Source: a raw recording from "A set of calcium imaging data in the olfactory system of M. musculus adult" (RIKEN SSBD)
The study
The authors image GCaMP signals in living adult mice, in sensory neurons, their axon terminals in olfactory bulb glomeruli, and mitral/tufted cells, comparing nasal airflow conditions and odors at several dilutions.

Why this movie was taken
It is one of a series testing mixtures of ethyl hexanoate and benzaldehyde under periodic or continuous airflow. Here the mixture is 'EHXbz' 1:10000 (read from the file label; proportions unknown) with periodic airflow, one artificial sniff per 0.6 s (inferred). The signal is thought to come from mitral/tufted cell dendrites in glomeruli; nothing is labelled in the frames. Both panels show the same 509 x 24 µm strip, 0.66 µm per displayed pixel. Top: GCaMP fluorescence in gray (brighter when calcium rises). Bottom: dF/F against the mean of 41-46 s, blurred by 4 µm: black no change, red to yellow to white increase, blue to cyan decrease. 188 frames, 0.106 s apart, each the mean of 3 scans, cover 41.0-60.8 s of a 315 s recording. Stimulus times were not recorded; onset of the first of six odor presentations is inferred at about 48 s, and its end is unknown. Motion and bleaching are not corrected. Not chosen for its content; it may be uneventful.

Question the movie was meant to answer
Does fluorescence along the strip change during the recording, and if so where, when, in which direction, and with any rhythm related to the airflow?

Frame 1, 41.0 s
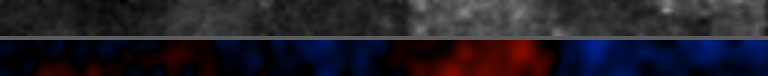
The strip probably crosses several glomeruli of the olfactory bulb, the round neuropil units where sensory axons carrying one odorant receptor type contact the apical dendrite tufts of mitral and tufted cells. When inhaled odor or airflow pressure excites the sensory neurons, their terminals release glutamate, calcium enters the dendrites, and GCaMP brightens; periglomerular and short-axon cells restrain this drive and can push a neighbouring glomerulus below its resting level. Because air is drawn through the nose about every 0.6 s, input may arrive in pulses, and the experiment asks which glomeruli the dilute ethyl hexanoate and benzaldehyde mixture recruits, and whether they follow that rhythm.

The mixture has probably not yet arrived, so the dendrites should be showing ongoing activity. One patch roughly 110 µm wide, a plausible size for a single glomerulus, is brighter than its surroundings, which may reflect denser labelled dendrites or higher resting calcium. That same patch sits modestly above its own 41-46 s average, while the adjoining stretch on one side sits slightly below its average. This suggests that glomeruli fluctuate separately before odor, perhaps at different phases of the airflow cycle, though spontaneous activity, slow drift or tissue movement could produce the same pattern in one frame.

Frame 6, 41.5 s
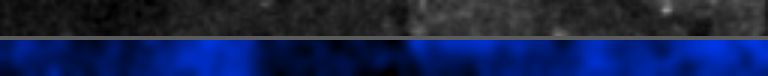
Calcium in the dendrites rises and falls together across most of the strip within half a second, as expected if one artificial sniff excites many glomeruli before odor. The bright glomerulus, already raised at 41.0 s, peaks near 41.1 s and is below its average by 41.3 s. The neighbouring stretch that started low rises later, stays raised at 41.2 s, and falls clearly only by 41.4 s. A dimmer, glomerulus-sized patch farther away swings strongly too, while the neuropil between it and the bright glomerulus changes little.

So the opening contrast probably reflected a phase lead, not independent fluctuation. Airflow pressure on sensory neurons could drive this, with differing input timing or local inhibition setting each glomerulus's delay. Small bright structures hold their positions, which argues against sideways movement, but axial motion with each breath could still contribute. The duration suits a 0.6 s cycle, but less than one full cycle cannot establish a rhythm.

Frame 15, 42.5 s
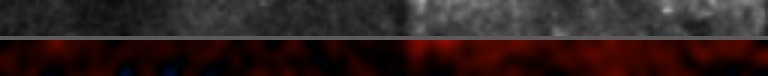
The dendrites now repeat the same rise and fall in the same order, so the strip is probably following the artificial sniff before odor arrives. From a shared low at 41.5 s, the bright glomerulus and the distant dim patch jump above average together within about 0.1 s, while the neighbouring stretch lags and is raised only by 41.7 s. All are low again at 42.1 s. The two leaders jump again by 42.3 s, and the neighbour catches up by 42.4 s, just before the dim patch fades. With the 41.1 s peak, this gives pulses about 0.6 s apart, matching the inferred airflow cycle.

Airflow-sensitive sensory neurons probably deliver a brief volley each cycle, with the neighbour delayed by later input or stronger early inhibition. In a companion recording of this strip under continuous airflow the rhythm is absent, so the animal's own breathing or heartbeat is unlikely to produce it. Air pulses could still nudge the tissue, but the repeated lag and the weaker swing in the neuropil between the leaders argue against a uniform brightness artefact.

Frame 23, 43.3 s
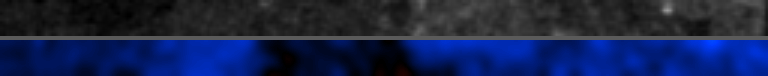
The dendrites complete another cycle, supporting a roughly 0.6 s airflow rhythm before the inferred odor onset. After the strip falls at 42.6 s, the distant dim glomerulus turns first, edging above its average at 42.8 s while the bright glomerulus and its neighbour remain low. It surges by 42.9 s, about 0.6 s after its previous rise, then fades at 43.0 s as the neighbour peaks. The neighbour is already raised at 42.9 s, so its lag looks shorter in this cycle. With samples 0.1 s apart, the dim glomerulus's small lead over the bright one need not mean that its sensory input arrives first.

By 43.2 s calcium falls almost everywhere at once, and the trough persists at 43.3 s, about as deep as the last. Sensory drive ending, perhaps helped by presynaptic inhibition, could explain this: the decline has a time constant near 0.2 s, plausible for a fast GCaMP. Small bright structures keep their positions while they dim. The neuropil between the leaders again changes only a little, which argues against a uniform brightness dip.

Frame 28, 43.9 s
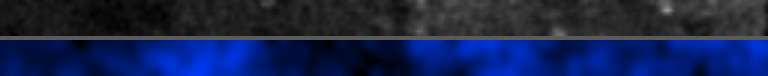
The dendrites go through one more full cycle, trough to trough in about 0.6 s, so the sniff-locked rhythm continues before the inferred odor onset. The distant dim glomerulus again leads: it climbs above its average by 43.4 s, when the bright glomerulus has only just recovered, and peaks with most of the strip at 43.5 s. Both leaders weaken by 43.6 s and are low at 43.8 s. The neighbour is still raised at 43.6 s and near its average at 43.8 s, before everything is low at 43.9 s.

The tissue on the dim glomerulus's far side also falls late, so early and late regions alternate along the strip. Separate sensory inputs with their own delays explain that better than a travelling wave or simple tissue tilt, though axial motion may add to the swing. These troughs need not mean inhibition: the reference average includes the peaks, so dendrites merely returning toward rest would read as decreases.

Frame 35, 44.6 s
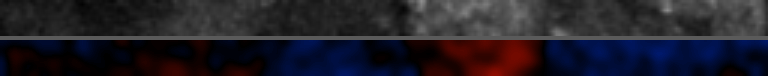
The dendrites complete another pulse about 0.6 s after the last, with shared lows at 43.9 s and 44.5 s, and begin the next, but the order has shifted: the bright glomerulus now leads. It is back near its average at 44.0 s while the dim glomerulus and the neighbour are still low. The two leaders are both high at 44.1 s, and the neighbour peaks at 44.2 s as the bright glomerulus fades. By 44.6 s the bright glomerulus has surged again, with the dim one only near its average and the neighbour still low.

The two leaders are thus nearly simultaneous: averaged over the cycles before odor they peak within a few milliseconds of each other, and coarse sampling of a short cycle can make either seem first. The neighbour's lag is the sturdier feature, about 50 ms on average, probably reflecting later sensory input or local inhibition. Small bright structures remain visible through the trough while the surrounding neuropil dims, which weakens, but does not exclude, axial motion as the main cause.

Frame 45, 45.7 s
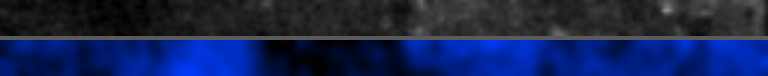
The dendrites complete two more airflow-locked cycles, with strip-wide lows at 45.1 s and 45.7 s, 0.6 s apart, extending the low at 44.5 s. The bright glomerulus leads the first pulse and is already fading at 44.8 s, when the neighbour and far end are raised. In the second, the dim glomerulus is strongest at 45.3 s while the bright one is only slightly raised. By 45.4 s the bright one is back near average and the neighbour is still up. The neighbour's lag thus persists, while the leaders' relative strength varies, probably from cycle-to-cycle sensory drive, although a brief peak could be missed.

The neuropil between the leaders is weakly modulated rather than flat: it dips at 45.1 s and rises by 45.4 s, yet stays near average at 45.7 s while both leaders are deeply low. It is probably another glomerulus, about 90 µm wide, with weaker and later airflow input: in companion recordings under continuous airflow it fluctuates as one unit, independently of its neighbours and ending at the same borders. Such spatial differences favour local drive over shared motion. No sustained rise suggests odor yet.

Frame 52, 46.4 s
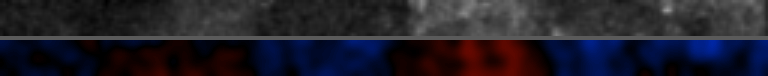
The dendrites complete another airflow-locked pulse, with lows at 45.7 s and 46.3 s again 0.6 s apart, and begin the next with no sustained rise to suggest odor. Calcium is still low at 45.8 s, least in the two leading glomeruli, then jumps across most of the strip by 45.9 s, again most strongly in the leaders. The neighbour reaches only about half the bright glomerulus's rise then and matches it a frame later, so its usual short delay is present. The leaders fade toward average at 46.1 s, when the neighbour is still modestly raised, and everything is low by 46.2 s.

At 46.4 s the split returns: the bright glomerulus rises and the dim one is slightly raised, while the neighbour, the far end and the neuropil between the leaders remain low. The sharp change at the bright glomerulus's border suits separate sensory inputs to adjacent glomeruli better than uniform tissue movement.

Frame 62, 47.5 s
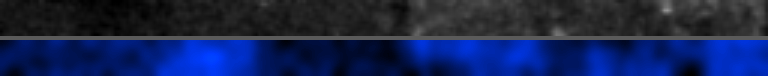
The dendrites complete two more airflow-locked pulses, with strip-wide lows at 46.9 s and 47.5 s continuing the 0.6 s spacing from 46.3 s. Calcium is raised across the strip at 46.6 s and again by 47.1 s, then fades before each low, so no sustained odor response has appeared. The bright glomerulus's pulse at 46.5 s, about 20% above average, is its largest so far.

The neuropil between the two leading glomeruli, probably a weakly driven glomerulus itself, keeps its own timing. It is raised at 46.7 s, when the dim glomerulus has already dropped below average, yet it stays near average at 47.1 s while both leaders surge. Its input is probably weaker and later. The neighbour also keeps its short delay: it trails at 47.0 s, has nearly caught up at 47.1 s, and outlasts the bright glomerulus at 47.3 s.

The 47.5 s low is deepest in the dim glomerulus and stops abruptly at its border. That suits glomerulus-specific input, although axial motion could also respect such a border where dendrite density differs.

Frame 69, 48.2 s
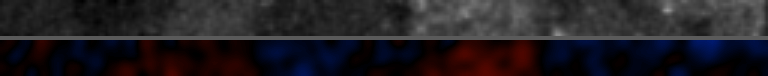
The dendrites complete one more airflow-locked pulse, with the low at 48.1 s again 0.6 s after the one at 47.5 s, and show no odor response yet although the inferred onset has arrived. Both leading glomeruli rise by 47.7 s. The bright one is weakening by 47.8 s, just as the neighbour and far end grow stronger, and at 48.0 s it is clearly low while most of the neighbour is only slightly below average. At 48.2 s the bright glomerulus is recovering while the neighbour remains slightly low.

The neighbour's delay is therefore clear in both the rise and the fall, probably through later sensory input or local inhibition. Adjacent tissue peaking at different times is hard to explain by uniform axial motion alone, though motion could still deepen the shared low.

The new rise is no larger than earlier ones. If odor entered near 48 s, this sniff may be the first to carry it, and receptor transduction could delay any effect.

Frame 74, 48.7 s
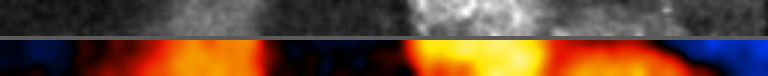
Odor-driven excitation has very probably reached the glomeruli. The dendrites first complete an ordinary airflow pulse, rising across the strip at 48.3 s and reaching a shared low at 48.6 s. Within about 0.1 s, calcium then surges far above any earlier pulse, to roughly 85% above average in the bright glomerulus, 55% in the dim one and 40% in the neighbour. The sniff that began near 48.2 s therefore probably carried no effective odor; this next one appears to be the first that did.

The neighbour rises with the leaders but has reached only about half the bright glomerulus's level, so it may keep its short delay under strong odor input, or simply respond less; one frame cannot tell. The neuropil between the leaders stays near average, and small structures hold their positions, so this surge cannot be mainly axial motion. Sensory neurons with receptors for one or both odorants probably release glutamate onto these three regions.

The far end stays low across an oblique border with the neighbour, revealing a separate unit. Lateral inhibition could hold it down, but it was already low at 48.6 s.

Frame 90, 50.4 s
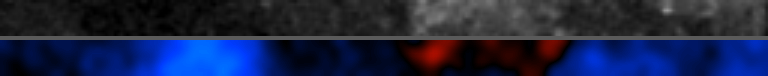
The odor excites three glomeruli strongly on two successive sniffs, then their responses diverge. The bright glomerulus reaches about 140% above average near 48.9 and 49.5 s, its neighbour 80-100%, and both stay raised at 49.3 s, so calcium rides on a higher level between sniffs. On the second sniff the bright glomerulus is nearly at its peak at 49.4 s while the neighbour has only begun, so the neighbour's delay survives strong odor drive.

The dim glomerulus bursts to about 60% and 50% but shuts off first: it is already fading at 49.6 s, falls below average by 49.8 s and lies about 30% below by 50.4 s. At 50.0-50.1 s the bright glomerulus pulses again, more weakly, while the neighbour declines to average without a pulse and the dim one keeps sinking. Tissue at both ends of the strip pulses upward then, so this suppression is selective, not a motion effect. Lateral or presynaptic inhibition, sensory adaptation or odor removal could cause it; in other work suppressed mitral/tufted calcium was nearly always matched by less glutamate input [PMC8059884].

The far end keeps the airflow rhythm. The tissue beyond the dim glomerulus reaches about 20%, over twice its usual pulse, probably a weak odor response.

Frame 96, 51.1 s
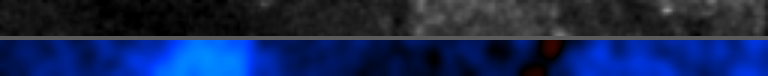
The sniff keeps driving the bright glomerulus while the dim one stays silenced. Calcium in the bright glomerulus starts to rise at 50.5 s, peaks strongly at 50.6-50.7 s, about 0.6 s after the 50.1 s pulse, and is nearly back to average by 51.0 s. At 51.1 s it is slightly below average, but its troughs before odor were two to three times deeper, so some raised calcium probably persists between sniffs even as the pulses shrink. Odor drive is probably weakening, by adaptation or odor removal, or inhibition has built up.

The dim glomerulus stays about 30% below average with no clear pulse, well below its deepest troughs before odor, although tissue at both ends of the strip pulses at 50.7 s. Having now missed two sniffs, it has probably lost most of its effective sensory drive, through presynaptic inhibition or adapted receptor neurons, with postsynaptic inhibition perhaps adding. The neighbour differs: it still lifts with the sniff, but only from below average to about average, as a pulse on a lowered level. Such glomerulus-specific outcomes are hard to explain by breathing motion alone.

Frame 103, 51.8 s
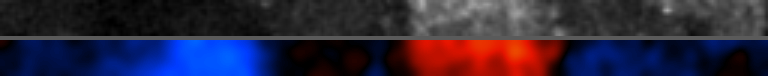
The sniff still drives the bright glomerulus, while the dim one stays suppressed but is not fully silent. Calcium in the bright glomerulus rises at 51.2 s, peaks at 51.3 s, about 0.6 s after its last peak, returns to near average by 51.6 s and surges again at 51.8 s. Its low stays near average while the neighbour and far end fall clearly below, so the odor-raised level between its pulses still lingers.

The dim glomerulus lifts by only a percent or two at 51.3-51.4 s, sinks again, then rises somewhat more at 51.8 s together with the bright glomerulus while still far below average. A small sniff-driven input probably survives on a strongly lowered level and may be growing, which fits presynaptic or postsynaptic inhibition or partial adaptation better than complete loss of drive.

The neighbour peaks only at 51.4 s, barely above average, after the bright glomerulus. It thus keeps its delay while its odor excitation has gone and its level between pulses has dropped.

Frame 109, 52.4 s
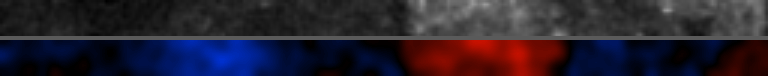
The sniff still drives the bright glomerulus, and the suppressed dim one is regaining its input. Calcium in the bright glomerulus peaks at 51.9 s, 0.6 s after its last peak, then falls slightly below average by 52.2 s and rises again at 52.4 s. That low remains much shallower than the neighbour's, so a little raised calcium or sustained drive probably persists.

The dim glomerulus now makes a small but clear pulse of its own, from about 34% below average at 51.7 s to 25% below at 51.9 s, and sinks back by 52.2 s. At 52.4 s it rises more abruptly, to about 15% below, together with the bright glomerulus, as the two leaders did before odor. Two growing pulses in step with the sniff suggest that sensory drive is breaking through as presynaptic inhibition or adaptation eases, although full recovery is far off.

The neighbour only reaches about average at 51.9-52.0 s, while the far end pulses clearly above it, so the neighbour's weak response is local, not a loss of airflow drive across the strip.

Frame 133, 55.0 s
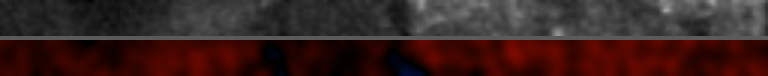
The glomeruli return stepwise toward the shared airflow rhythm as the odor's effects wane. Every sniff now produces a pulse, near 52.5, 53.1, 53.7, 54.3 and 54.9 s. In the dim glomerulus each swing is larger than the last: its peaks climb from about 13% below average to average near 53.1-53.7 s and to more than 10% above by 54.9 s. Its lows recover more slowly, from about 30% below average at 52.9 s to about 25% at 54.7 s. Sensory drive is probably returning pulse by pulse as presynaptic inhibition or receptor adaptation eases; a step back on odor removal would look more abrupt.

The bright glomerulus falls clearly below average with the whole strip at 52.9 s, so most of the raised calcium between sniffs has gone. Its pulses shrink to about 15-20% above average, close to their size before odor. The neighbour's peaks climb back above average, still slightly after the bright glomerulus's, so by 55.0 s the two look similar mainly because the bright one is already fading. Odor has probably cleared or lost effect.

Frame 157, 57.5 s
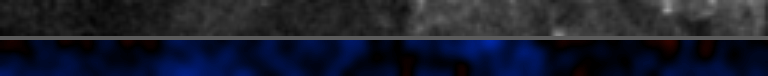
The glomeruli have returned to the airflow rhythm they showed before odor, and the dim one has regained its full response. At 55.5 s calcium in the dim glomerulus already rises almost 20% above average, as in the strongest pulses before odor, and at 56.7 s it rises slightly more and exceeds the bright glomerulus. Its lows have also returned to their earlier depth. Presynaptic inhibition or receptor adaptation has probably eased; a slight rebound is possible.

The phase order is the familiar one. At 55.4 s both leaders are raised while the neighbour and far end are low; at 56.2 s those later regions are still raised while the leaders have settled near average. The bright glomerulus now pulses about as strongly as before odor, so its odor drive has gone.

Strip-wide lows at 55.8 and 57.1 s, about two cycles apart, fit the 0.6 s rhythm. Neuropil between the leaders again swings less, favouring local input, though axial motion may deepen these lows.

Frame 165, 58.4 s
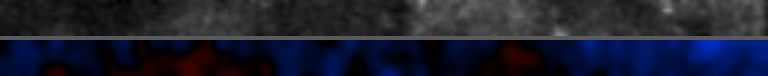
The glomeruli run through a full airflow cycle in the order they showed before odor, so local timing has largely recovered. As the strip falls at 57.5 s, both leading glomeruli are already below average while the neighbour is still near it; all are low at 57.6 s. By 57.8 s calcium has jumped in the two leaders but hardly in the neighbour, which rises with the far end at 57.9 s and still matches or exceeds the bright glomerulus at 58.0 s. After the next shared low at 58.3 s, about 0.6 s after the last, the leaders recover first again at 58.4 s.

The dim glomerulus again gives the largest relative rise, about two cycles after its surge at 56.7 s. Restored sensory input now seems likelier than a single rebound, though mild lingering facilitation is possible. Neuropil between the leaders barely rises during the pulse, which favours separate local inputs, but axial motion may deepen the shared lows.

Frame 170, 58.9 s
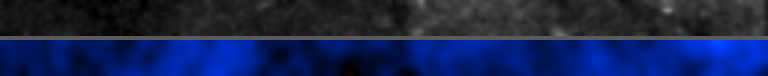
The dendrites complete another airflow-locked pulse with no renewed odor response, and the low at 58.9 s comes about 0.6 s after the one at 58.3 s. The head start the two leading glomeruli had at 58.4 s is short: by 58.5 s the neighbour and far end have jumped from well below average to well above it. At 58.6 s the neighbour gains while the dim glomerulus weakens, and at 58.7 s the whole strip is back near average. Its input is thus probably only slightly later than the leaders', about 50 ms on average, near the limit of this sampling.

The dim glomerulus again gives the strongest rise, at 58.5 s, supporting restored sensory drive. Its rise and its fall by 58.8 s stop at the same sharp border with the weakly modulated neuropil between the leaders. That suits a glomerulus with its own input. Calcium falls from high to low within about 0.2 s, close to the rate at which the same dendrites lost calcium when their odor bursts ended, so the fall does not by itself require axial motion.

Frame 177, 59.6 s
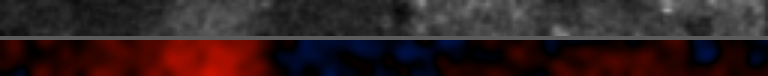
The dendrites complete another airflow-locked pulse without renewed odor excitation, then begin the next in an unusual order. From the low at 58.9 s, both leading glomeruli rise by 59.0 s while most of the neighbour and far end stay slightly low; these join at 59.1 s. At 59.2 s the bright glomerulus has faded to about the neighbour's level, so the usual short lag holds. The strip is low again at 59.4-59.5 s, about 0.6 s after the last low.

At 59.6 s the dim glomerulus surges alone: the bright one only regains its average, and the neighbour is already slightly above it. The bright glomerulus probably receives weaker or later sensory drive on this sniff, so the recovered order is a tendency, not a fixed sequence. Its normal pulse one cycle earlier, and a similarly weak one at 45.3 s before odor, suggest ordinary variation more than lingering odor adaptation.

The strip-wide drop between 59.2 and 59.4 s is no faster than earlier pulses and fits calcium decay; shared motion could not easily explain the selective surge.

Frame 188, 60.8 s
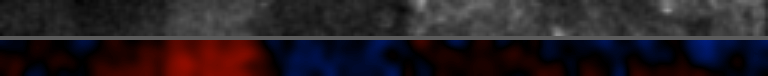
The airflow keeps driving all the glomeruli, but the bright one now responds weakly while the dim one stays strong. The bright glomerulus falls well below average at 59.8 s while the neighbour is still raised, so its earlier fall persists. All are low at 60.1 and 60.6 s, fitting the 0.6 s cycle. In the pulses between and after, the dim glomerulus surges at 60.3 and 60.8 s, but the bright one barely exceeds its average. The neighbour and far end strengthen at 60.4 s, when the neuropil between the leaders also rises late.

Two full pulses are weak in a row and the last is only beginning when the recording stops. Lingering odor adaptation is an unlikely cause, because the bright glomerulus pulsed at its normal strength for several seconds until 59.1 s. Its level also wanders by several percent in companion recordings and gave one equally weak pulse here before odor, so a spontaneous dip in drive is more likely; slow focus drift could contribute. No renewed odor excitation appears by the end: the rhythm has recovered, and the changed balance among glomeruli may be temporary.

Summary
Sensory neurons carry airflow and odor signals into olfactory bulb glomeruli, where glutamate raises calcium in what are probably mitral/tufted dendrites, and local interneurons restrain that drive. From 41.0 to about 48.6 s, before effective odor, the dendrites rose and fell every 0.6 s. The bright and dim glomeruli led almost together, and the bright one's neighbour followed about 50 ms later on average (split visible at 44.6 s). The weakly modulated stretch between the leaders is probably a further glomerulus.

At 48.7 s odor very probably arrived: all three regions surged, while the stretch between the leaders stayed near average. Two strong bursts peaked near 48.9 and 49.5 s, up to about 140% above average in the bright glomerulus. The dim glomerulus shut off first, fell below average by 49.8 s and sank about 30% below, almost without pulses until 51.9 s. Its pulses then grew sniff by sniff to their earlier size by 55.5 s. The bright glomerulus kept pulsing with shrinking strength until about 53 s, while the neighbour was weakly suppressed. The airflow rhythm continued to 60.8 s, with weak bright-glomerulus pulses from 59.6 s.

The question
Yes, fluorescence changes, and the movie answers the question clearly for place, direction and rhythm, but only partly for cause. Pulses 0.6 s apart appear before, during and after odor, as in the lows at 44.5, 45.1, 45.7 and 46.3 s. Companion recordings of this strip under continuous airflow lack this rhythm, so it depends on the air pulses and not on breathing or heartbeat. Mechanosensitive sensory neurons are a plausible source: in other work airflow alone drives sensory axons in about half of glomeruli [PMC13116878]. The large increase at 48.7 s is confined to three regions, with a weak one joining beyond the dim glomerulus by 49 s, and the dim glomerulus then decreases from 49.8 s to about 53 s. Airflow and odor times were not recorded, so sniff phase and odor onset are inferred. Motion driven by the air pulses cannot be excluded for the strip-wide swing, but sideways shifts are negligible and cannot explain the selective surge or suppression.

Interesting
The dim glomerulus switches from excitation to several seconds of suppression while the bright one keeps pulsing. The same switch occurs in the other recording with periodic airflow and, much more shallowly, under continuous airflow, as if much of what is lost is airflow-driven input. Presynaptic or lateral inhibition or receptor adaptation could do this; elsewhere, suppressed mitral/tufted calcium nearly always came with reduced glutamate input [PMC8059884]. I am sure of the switch, unsure of the cause. Imaging sensory terminals and dendrites together, with GABA-B receptors blocked, would help separate them.

The neighbour lags the bright glomerulus before, during and after odor, most clearly at 49.4 s, so strong input does not abolish the delay. That suggests later sensory input or slower local circuitry. I am fairly sure of the average lag, though single cycles are near the sampling limit. Faster imaging with recorded airflow would test it.

From 59.6 to 60.8 s the bright glomerulus pulses weakly while the dim one is strong. Normal bright pulses until 59.1 s, and similar spontaneous dips elsewhere, make ordinary variation likelier than lingering adaptation, but my confidence is low. Repeated trials and a calcium-insensitive reference fluorophore would distinguish these.

